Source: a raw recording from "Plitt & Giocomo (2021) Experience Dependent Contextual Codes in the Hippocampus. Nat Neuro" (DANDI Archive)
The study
Head-fixed mice ran virtual linear tracks whose appearance could be blended between two extremes (morph 0 and 1) during two-photon imaging of hippocampal CA1 through an implanted cannula. 'Rare morph' mice trained largely on the extremes; other groups saw all morphs equally often. The authors ask how prior experience shapes CA1 coding of position and context.

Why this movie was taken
It is one of many sessions, not chosen for what it shows. Awake female CaMKII-cre mouse R4, rare morph group; GCaMP6f in excitatory neurons of the pyramidal layer brightens as calcium rises. Left: fluorescence. Right: same field, rise above each pixel's clip median divided by local noise; fine speckle is noise. Clip 0 to 44.95 s, 140 frames, about 0.32 s apart (5 raw frames averaged, 2x2 binned, aligned, smoothed over neighbouring frames, so fast events are blurred). Scale not recorded. Lap 20 (morph 1) runs 2.8-25.7 s, lap 21 (morph 0.25) from 40.5 s past the end; between laps otherwise. The mouse is nearly still about 4-8 s and 34-38 s; no reward.

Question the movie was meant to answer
Which CA1 cells are active, when and where in the field, as the mouse runs, stops and moves between laps?

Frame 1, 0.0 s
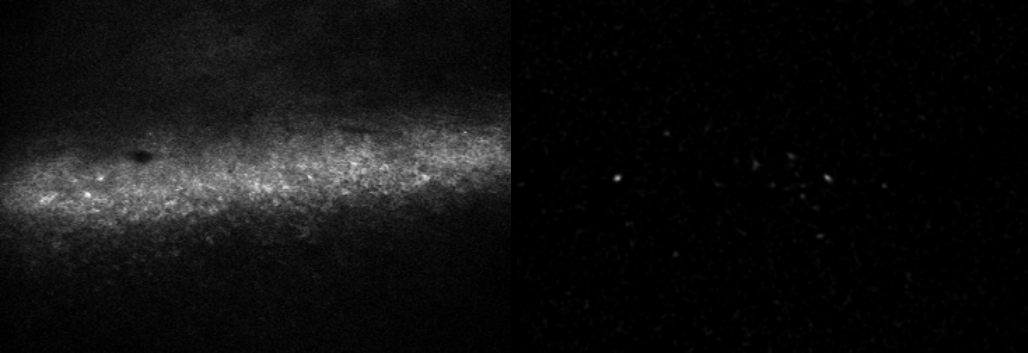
The band crossing the field is the CA1 pyramidal layer, where the densely packed somata of excitatory neurons carry GCaMP6f. The layer probably curves or tilts through the flat imaging plane, so the dim tissue on either side would be the dendrite- and axon-rich strata oriens and radiatum. The dark gap at the layer's edge is probably a blood vessel, which holds no indicator. When a pyramidal cell fires, especially in a burst, voltage-gated channels admit calcium, which binds GCaMP6f; the glow then outlasts the spikes by hundreds of milliseconds. In CA1 generally, inhibition keeps most cells quiet, and each place cell fires in a limited part of a track, with rates that can change with context. The experiment asks how this mouse, trained mostly on the extreme morphs, maps position and scene identity onto such cells.

The mouse is now between laps, 2.8 s before lap 20, and the population is sparsely active. Only two compact, soma-like spots rise clearly above their own baselines, one toward one end of the layer and one past its middle, with a few weaker ones scattered near the latter. Many cells bright in raw fluorescence show no rise, so their brightness probably reflects indicator level or resting calcium rather than current firing.

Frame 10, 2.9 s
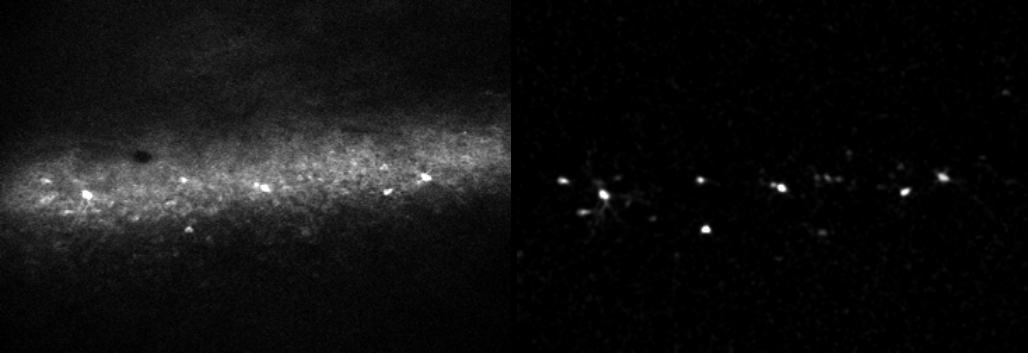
CA1 recruits a changing set of pyramidal cells as the mouse passes from the between-lap period into lap 20, rather than raising activity across the layer. The cell near one end that was active at the start peaks at about 1.3 s and has nearly faded by 2.9 s, as have the weaker cells past the middle. By 1.9 s mid-layer cells are active; later, a cell near the same end, one just outside the dense layer and two near the other end become strong. In mid-layer, one cell dims as its immediate neighbour brightens, which fits the weak spatial mapping of place fields known in CA1.

One strongly active cell lights thin branches around its soma, probably proximal dendrites filled with calcium by a burst. Most cells turn on before the lap begins, so the lap 20 scene alone cannot explain them. They may follow position, elapsed time or movement between laps, which this single passage cannot separate.

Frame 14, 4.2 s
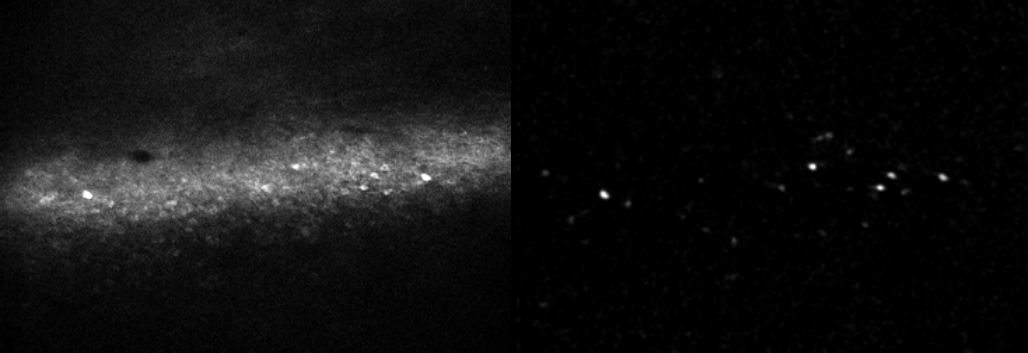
CA1 hands activity to a new group of pyramidal cells in the first second or so of lap 20, then quiets as the mouse comes nearly to rest. The mid-layer cell, the one outside the dense layer and one of the pair near the far end fade over about a second, as expected if they stopped firing and calcium was being cleared. From about 3.2 s, several cells past the middle switch on. One peaks near 3.6 s and fades, while three are still active at 4.2 s, two of them close to the fading member of the far-end pair.

The cell with lit branches keeps a bright soma, but its branches are lost by about 3.6 s. Thin dendrites generally clear calcium faster than somata, so its bursting has probably weakened, though a weak branch signal could simply sink into noise.

The newcomers could mark the start of the track, but its onset and the mouse's slowing come too close together to separate position from movement.

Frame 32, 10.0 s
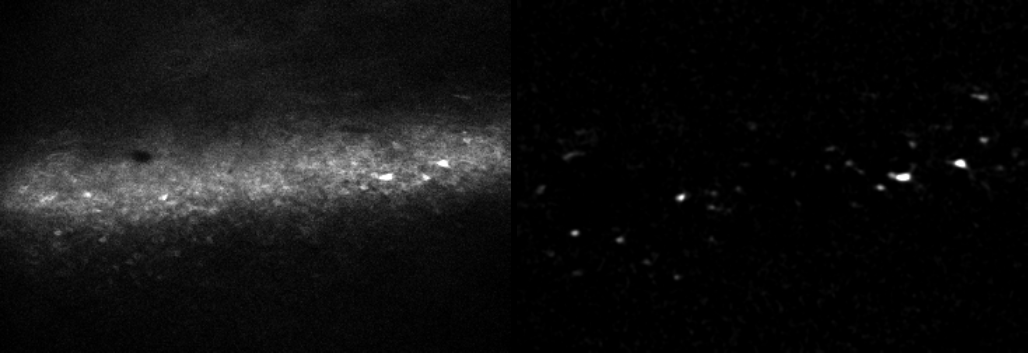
CA1 activity subsides while the mouse is nearly still, though not smoothly, and rebuilds as it runs again. Most cells active at 4.2 s fade by 7.1 s, as expected if drive to running-related place cells drops while calcium is cleared. Within this quiet, three cells brighten almost together at 5.2-5.8 s: a mid-layer cell, one of two neighbours past the middle and a cell at the layer's far end. Recorded speed is near zero, so running is unlikely to have triggered them. A sharp-wave ripple is possible but not recorded; CA1 place cells can also fire at rest when behavioural state shifts (PMC13400744). The far-end cell stays strong until about 8.7 s and is gone by 10.0 s, so it may favour rest.

The mid-layer cell and the same neighbour rekindle by 7.8 s, about when movement resumes, and the other neighbour follows by 8.7 s. This could be place firing scaled by movement, or a response to movement itself.

The mouse then runs from about 8 to 69 cm. By 10.0 s these cells fade as an adjacent cell, another toward the far end and several scattered cells light up, consistent with entry into the next place fields.

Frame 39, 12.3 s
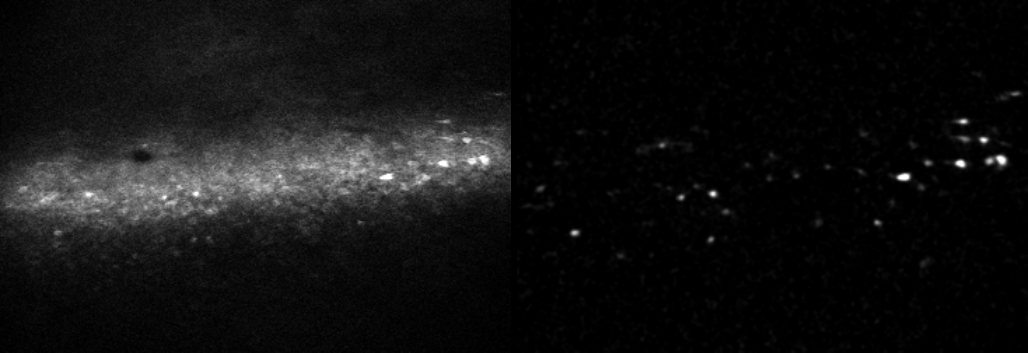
CA1 now overlaps several activity episodes of different lengths as the mouse moves on through lap 20. The large cell past the middle and the one toward the far end stay bright throughout. Somatic GCaMP6f would largely decay in 2.3 s, so they probably keep firing. The mouse runs at about 31 cm/s and covers some 60 cm meanwhile, so slow running cannot explain their persistence; long place fields could. Fine processes beside both are clearest at 10.3-10.7 s and lost by 11.6 s while the somata persist, which suggests weaker bursting with continued spiking.

Other cells are brief: two outside the dense layer peak around 10.3-10.7 s and are nearly gone by 11.6 s. At the far end, one cell switches on by 10.7 s and persists. Beside it, another peaks and gives way to an adjoining cell by 11.6 s, with a weaker neighbour joining, and one more cell lights up by 12.3 s.

This staggered recruitment fits overlapping place fields entered in turn. The far-end cluster could be chance or shared input; one pass cannot show whether these cells follow position, and only repeated morph 1 laps could.

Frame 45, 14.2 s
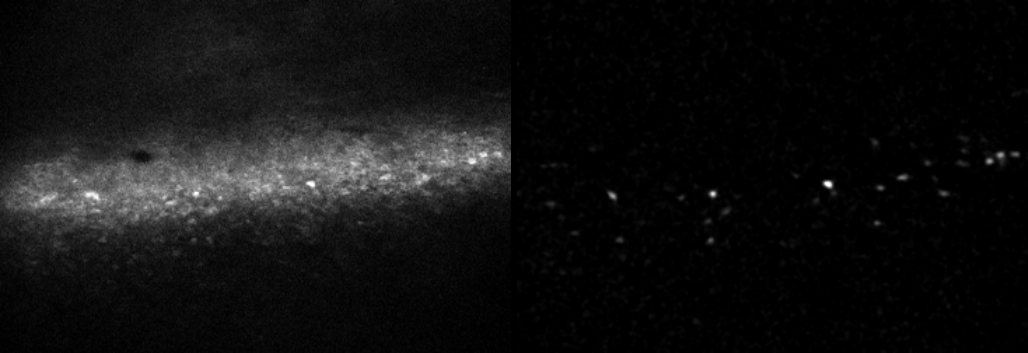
CA1 replaces much of its active group as lap 20 continues. At the far end, most of the clustered cells fade together over about a second from 12.6 s, as expected if they stopped firing at similar times and calcium was then cleared. The large cell past the middle stays strong until about 13.3 s and only then declines, so the cluster's loss is not a layer-wide drop in activity.

New cells take over one by one rather than as a group. A cell just outside the dense layer peaks at 12.6-12.9 s. One near the opposite end rises from 13.3 s and is waning by 14.2 s, and another, between mid-layer and the large cell, lights up sharply at 14.2 s. At the far end, a cell adjoining one that has faded peaks near 13.9 s, so neighbours there do not all share timing.

This staggered turnover fits the mouse leaving some place fields and entering others, though changes in speed could contribute. A mid-layer cell remains active across the handover, perhaps because its field is longer.

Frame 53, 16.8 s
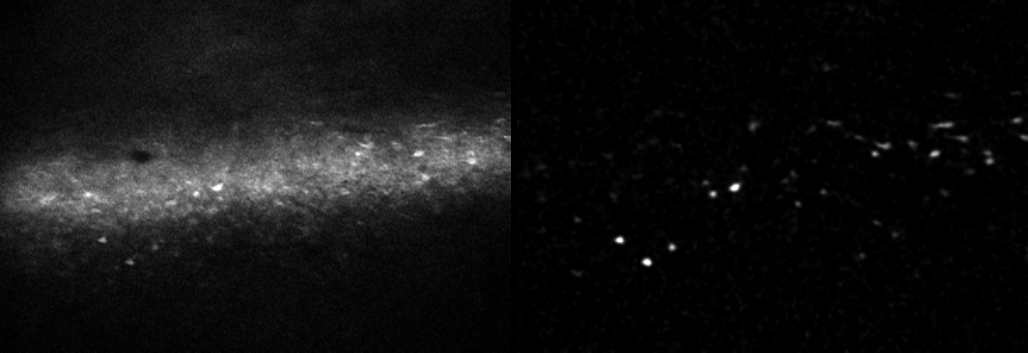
CA1 extends its turnover into a group of cells outside the dense layer and into fine processes along its opposite edge, as the mouse slows from about 36 to 11 cm/s. The cell that lit sharply at 14.2 s is waning at 15.2 s and largely dim by 15.5 s, as expected after a short bout of spikes. In mid-layer, the long-active cell slowly weakens from about 15.5 s while its neighbour, rising from 15 s, becomes the stronger by 15.9 s, which fits overlapping place fields.

Outside the dense layer, one cell peaks around 14.6-15.2 s, fades by 15.8 s and fires again by 16.5 s. A neighbour follows weakly, then strongly, and a third joins by 16.8 s. The first two also peaked together at 10.3-10.7 s. Repeated joint bouts suggest shared, fluctuating drive rather than one smooth field each.

From 15.2 s, elongated structures light up along the vessel-side edge toward the far end; more join by 16.5 s. They are probably dendrites of bursting cells, but a slight focal shift could also reveal them. Two compact somata nearby brighten only by 16.8 s, too late to explain the earliest processes.

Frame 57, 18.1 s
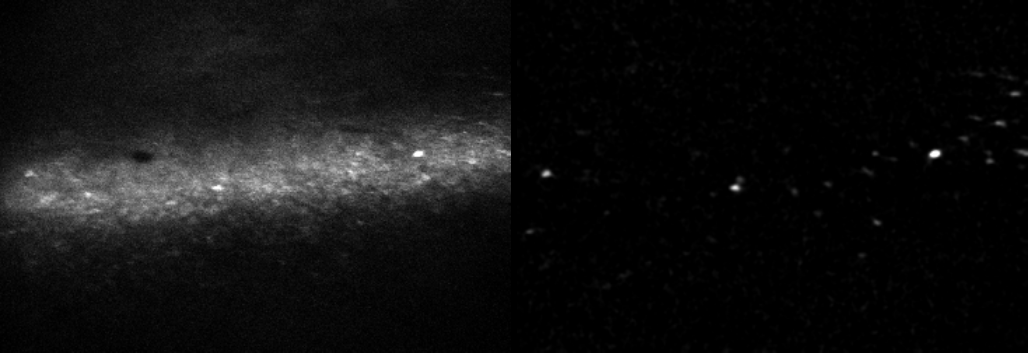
CA1 narrows its activity to a few strong pyramidal cells as lap 20 continues. Of the two compact somata near the processes, the one nearer the far end brightens sharply from 16.8 to 17.5 s and stays strong, probably through sustained firing, while the other fades. The three cells outside the dense layer decline together and are almost gone by 17.5 s, which supports the earlier idea of shared drive. In mid-layer, the long-active cell drops out and its neighbour, strong until 17.8 s, begins to weaken by 18.1 s. A cell at the opposite end switches on by 17.5 s and persists, so loss and recruitment still overlap, as expected between place fields.

The processes turn over as well: those nearest the somata dim first, while others farther out brighten or persist. Staggered dendritic activity could do this, but several changes bunch between 17.1 and 17.5 s, so a small focal shift may contribute. It would not readily explain the strong soma, whose rise began earlier.

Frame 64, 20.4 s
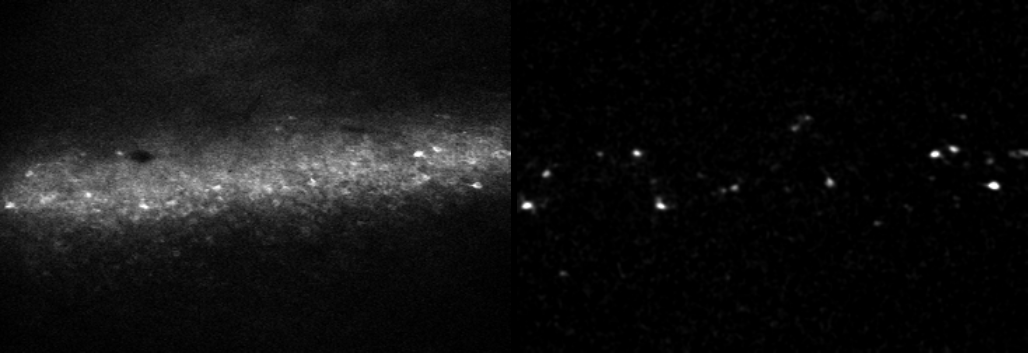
CA1 spreads activity back along the pyramidal layer as lap 20 nears its last few seconds, recruiting new cells while earlier ones decline. In mid-layer, the cell bright at 18.1 s gives way to an adjoining cell by 18.8 s, and both are weak by 19.7 s. Farther along, the cell that lit sharply at 14.2 s fires again, peaks at 18.8-19.1 s and falls to about half by 20.0 s, so it has at least two bouts on this lap rather than one compact field. A cell at the outermost far end is strong at 18.4-19.4 s and then fades.

New recruits are staggered: one near the far end rises by 19.4 s and stays strong, and a neighbour of the persistent soma joins at 19.7 s. Toward the opposite end, one cell strengthens by 20.0 s, and two more, one beside the vessel, are bright by 20.4 s. This fits entry into successive place fields; mean speed stays near 19-23 cm/s, so a speed change is a less likely driver.

The processes fade over about a second while the nearby soma persists. That gradual loss suits calcium clearance in dendrites, but slow focal drift remains possible.

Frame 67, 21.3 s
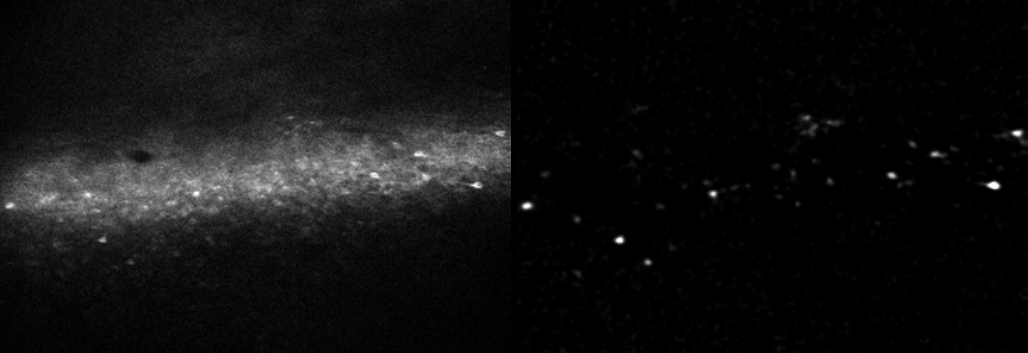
CA1 swaps part of its active group about four seconds before lap 20 ends, while a few cells keep firing. Toward the end opposite the far end, the cell beside the vessel, the earlier-strengthened cell and the one active since about 17.5 s all fade over about 0.9 s, as expected if spiking stopped and calcium was cleared. The outermost cell there, recruited only at 20.4 s, stays bright, so this is not a general loss of drive or focus. At the far end, the neighbour of the persistent soma fades first, that soma weakens, and the cell recruited at 19.4 s remains strong.

Replacements include cells already seen on this lap. The pair outside the dense layer that fired together earlier returns, one faint at 20.7 s and strong by 21.0 s, its partner following. The mid-layer cell that was active from 10 to 17 s and one past the middle build through 21.3 s, when a far-end cell brightens sharply. Repeated bouts suggest cells with several fields, or drive that fluctuates within the lap, rather than one field per cell.

Fine processes past the middle light up again by 21.3 s, probably dendrites of bursting cells, but a small focal shift probably contributes.

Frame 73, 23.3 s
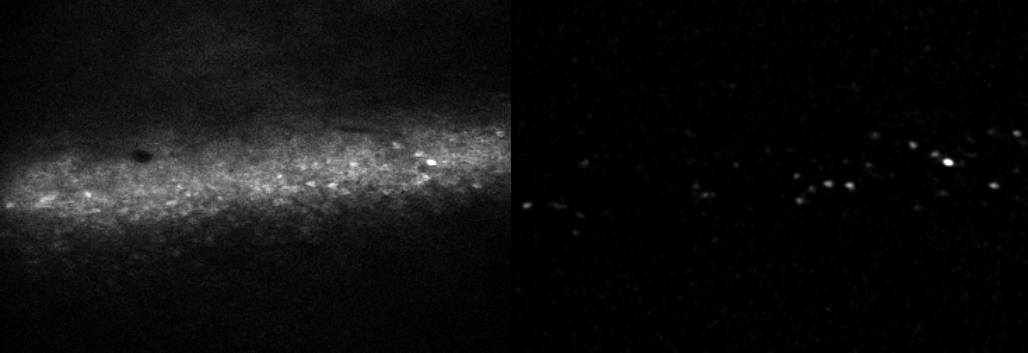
CA1 shrinks its active group and hands over to a few cells toward the far end, about 2.4 s before lap 20 ends. The cells outside the dense layer, the mid-layer cell and a neighbour that peaks near 22.0 s are nearly gone by 22.6-23.0 s. The two strongest far-end cells decline later, from about 22.6 s, while their thin processes disappear before their somata. That fits weakening bursts followed by slower somatic calcium clearance.

Between those cells and mid-layer, one cell peaks at 22.0-22.3 s and wanes, its neighbour holds a moderate level, and an adjoining cell goes from faint at 22.0 s to strong by 22.6 s, then stays bright. Past the middle, two more cells rise at 23.3 s; one of them also fired at 14.2 and 18.8 s. These later recruits argue against a general loss of focus, and again fit successive place fields. Mean speed rises from about 22 to 31 cm/s, so slowing does not explain the thinner active group.

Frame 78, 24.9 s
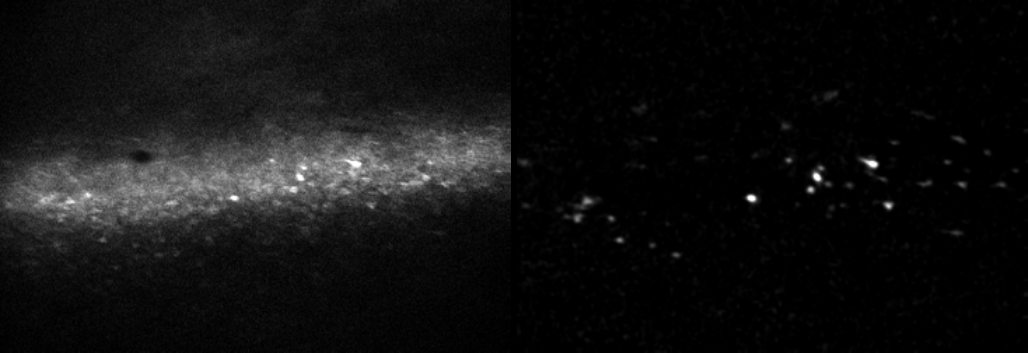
CA1 runs a rapid relay through neighbouring cells past the middle as lap 20 enters its last second. The pair rising at 23.3 s peaks by about 23.6-23.9 s and is nearly gone by 24.9 s. One adjoining cell peaks near 24.3 s, and another goes from faint then to strong by 24.6 s. The bright cell toward the far end meanwhile fades, largely gone by 24.6 s. This order fits a run through overlapping place fields, but adjacency may be chance.

Elsewhere, a mid-layer cell becomes strong by 24.6 s, and another past the middle brightens together with a tapered process, probably a proximal dendrite filled during a burst. Near the vessel-side end, one cell peaks briefly at 23.6-23.9 s and two more at 23.9-24.3 s. By 24.9 s weak cells appear outside the layer there.

Elongated structures return from 24.3 s at several sites. A focal shift may contribute, but hardly explains the staggered somata.

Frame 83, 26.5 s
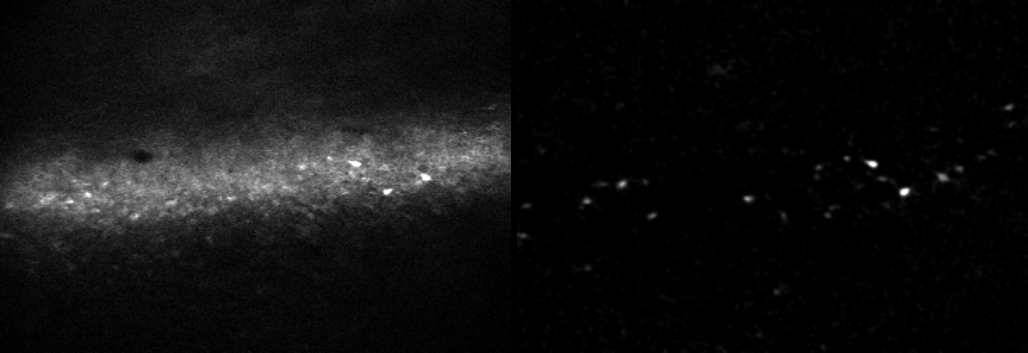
CA1 changes its active group as lap 20 ends at 25.7 s, but gradually, with no reset of the whole layer. One of the adjoining pair past the middle falls steadily from 24.6 s, so the lap's end cannot have started its decline; its partner and the mid-layer cell hold until about 25.2 s, too close to the boundary to separate. A cell near the layer's lower edge peaks around 25.5-25.9 s and is nearly gone by 26.5 s, and a cell toward the vessel-side end is strongest near 25.5 s before fading. These fit firing at the end of the track; recorded speed is steady near 31-32 cm/s.

The cell with the tapered process stays bright across the boundary, probably through continued spiking, so its activity is not confined to the lap. Beyond it, a cell goes from barely detectable at 25.9 s to strong by 26.5 s; it is one of the far-end pair that fired as lap 20 began. Weaker recruits follow farther along and near the vessel-side end. Coming after the lap, these may follow the between-lap state, between-lap position or elapsed time.

The elongated structures largely fade, through dendritic calcium clearance or slight refocusing.

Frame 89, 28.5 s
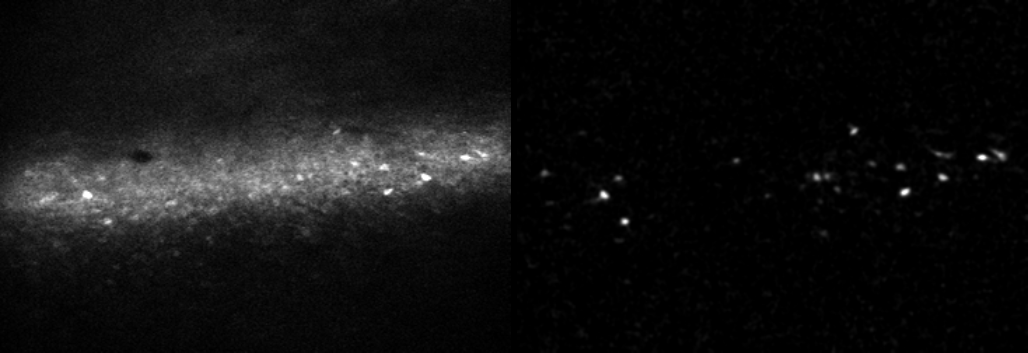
CA1 keeps recruiting pyramidal cells in staggered order about 1-3 s after lap 20, and some are cells that fired as that lap began. The mouse runs on at about 32 cm/s, so neither stopping nor the lap itself is needed for this turnover.

Near the vessel-side end, the cell that lit its branches at 2.9 s fires again, with branches radiating from its soma at 27.2-27.5 s. They are nearly lost by 28.1 s while the soma stays bright, which again suggests a burst filling proximal dendrites, then faster clearance there. Toward the far end, the cell recruited after the lap and a neighbour with fine branches, which peaks around 27.2 s and declines, are the far-end pair of 2.6-3.6 s. So three cells that came on around the start of lap 20 return just after its end. This would fit firing tied to the transition between laps, though one repeat could be chance.

The recruited cell dims until 28.1 s, then rebrightens, probably with a second bout of spikes. Other cells are new: near the vessel-side end one peaks at 26.8-27.2 s and another is strong only at 28.5 s. The outermost far-end cell builds through 28.5 s beside an elongated structure, perhaps an active dendrite.

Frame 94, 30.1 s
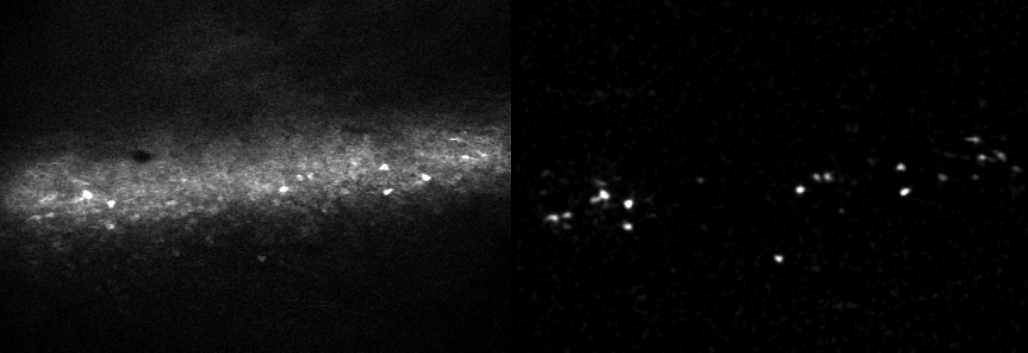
CA1 reaches its broadest recruitment so far between laps, around 28.8-29.8 s, while the mouse runs at about 36 cm/s, and much of it takes the form of short relays among neighbouring pyramidal cells near the vessel-side end. The cell that radiated branches earlier stays bright, while a structure against its soma lights by 28.8 s, peaks at 29.1-29.4 s and wanes; this is probably a second cell, though a thick dendrite is possible. Nearby, the cell strong at 28.5 s fades as one overlapping it takes over by 29.8 s, and another just above goes from faint at 29.4 s to strong by 30.1 s. Nearer that end, a cell peaks at 29.4-29.8 s before its neighbour.

Past the middle, two adjacent cells peak together at 28.8-29.4 s, with faint processes around them, then dim as a third beside them switches on. A soma far outside the layer also appears by 29.8 s, perhaps a displaced pyramidal cell.

At the far end, the outermost cell and its process decline, yet a cell nearer the middle stays strong. Such mixed timing argues against one shared between-lap signal, but fast running could still scale the whole sequence.

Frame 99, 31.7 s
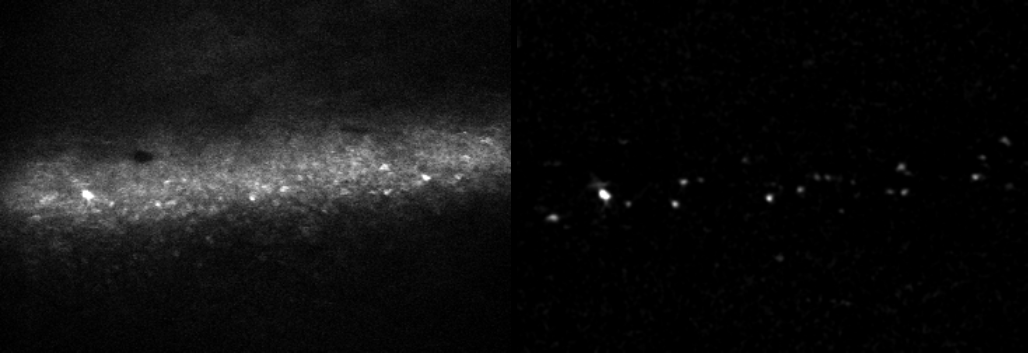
CA1 thins its between-lap activity to one dominant pyramidal cell and a few recruits, about 2-3 s before the next reported stop. The branch-bearing cell near the vessel-side end rekindles: fine processes spread around its soma at 30.4-31.0 s, and the soma stays intense after most of them weaken, as expected if a new burst refilled proximal dendrites. The structure against it is largely gone by 30.7 s, which favours a separate cell, though faster-clearing dendrite remains possible. Two neighbours fade, one by about 30.7 s and the other more slowly, and a nearby elongated process flares at 30.7 s, then wanes, perhaps a dendrite of an unseen cell.

Past the middle, the displaced soma drops from 31.0 s. The cell that had replaced the adjacent pair declines as another close by becomes strong by 31.4 s, and two cells nearer the vessel join by 31.4-31.7 s. Recruitment therefore continues as most cells clear calcium. The mouse is still running at about 38 cm/s, so slowing cannot account for the thinning, which must come from elapsed time, position between laps or the end of those cells' own bouts.

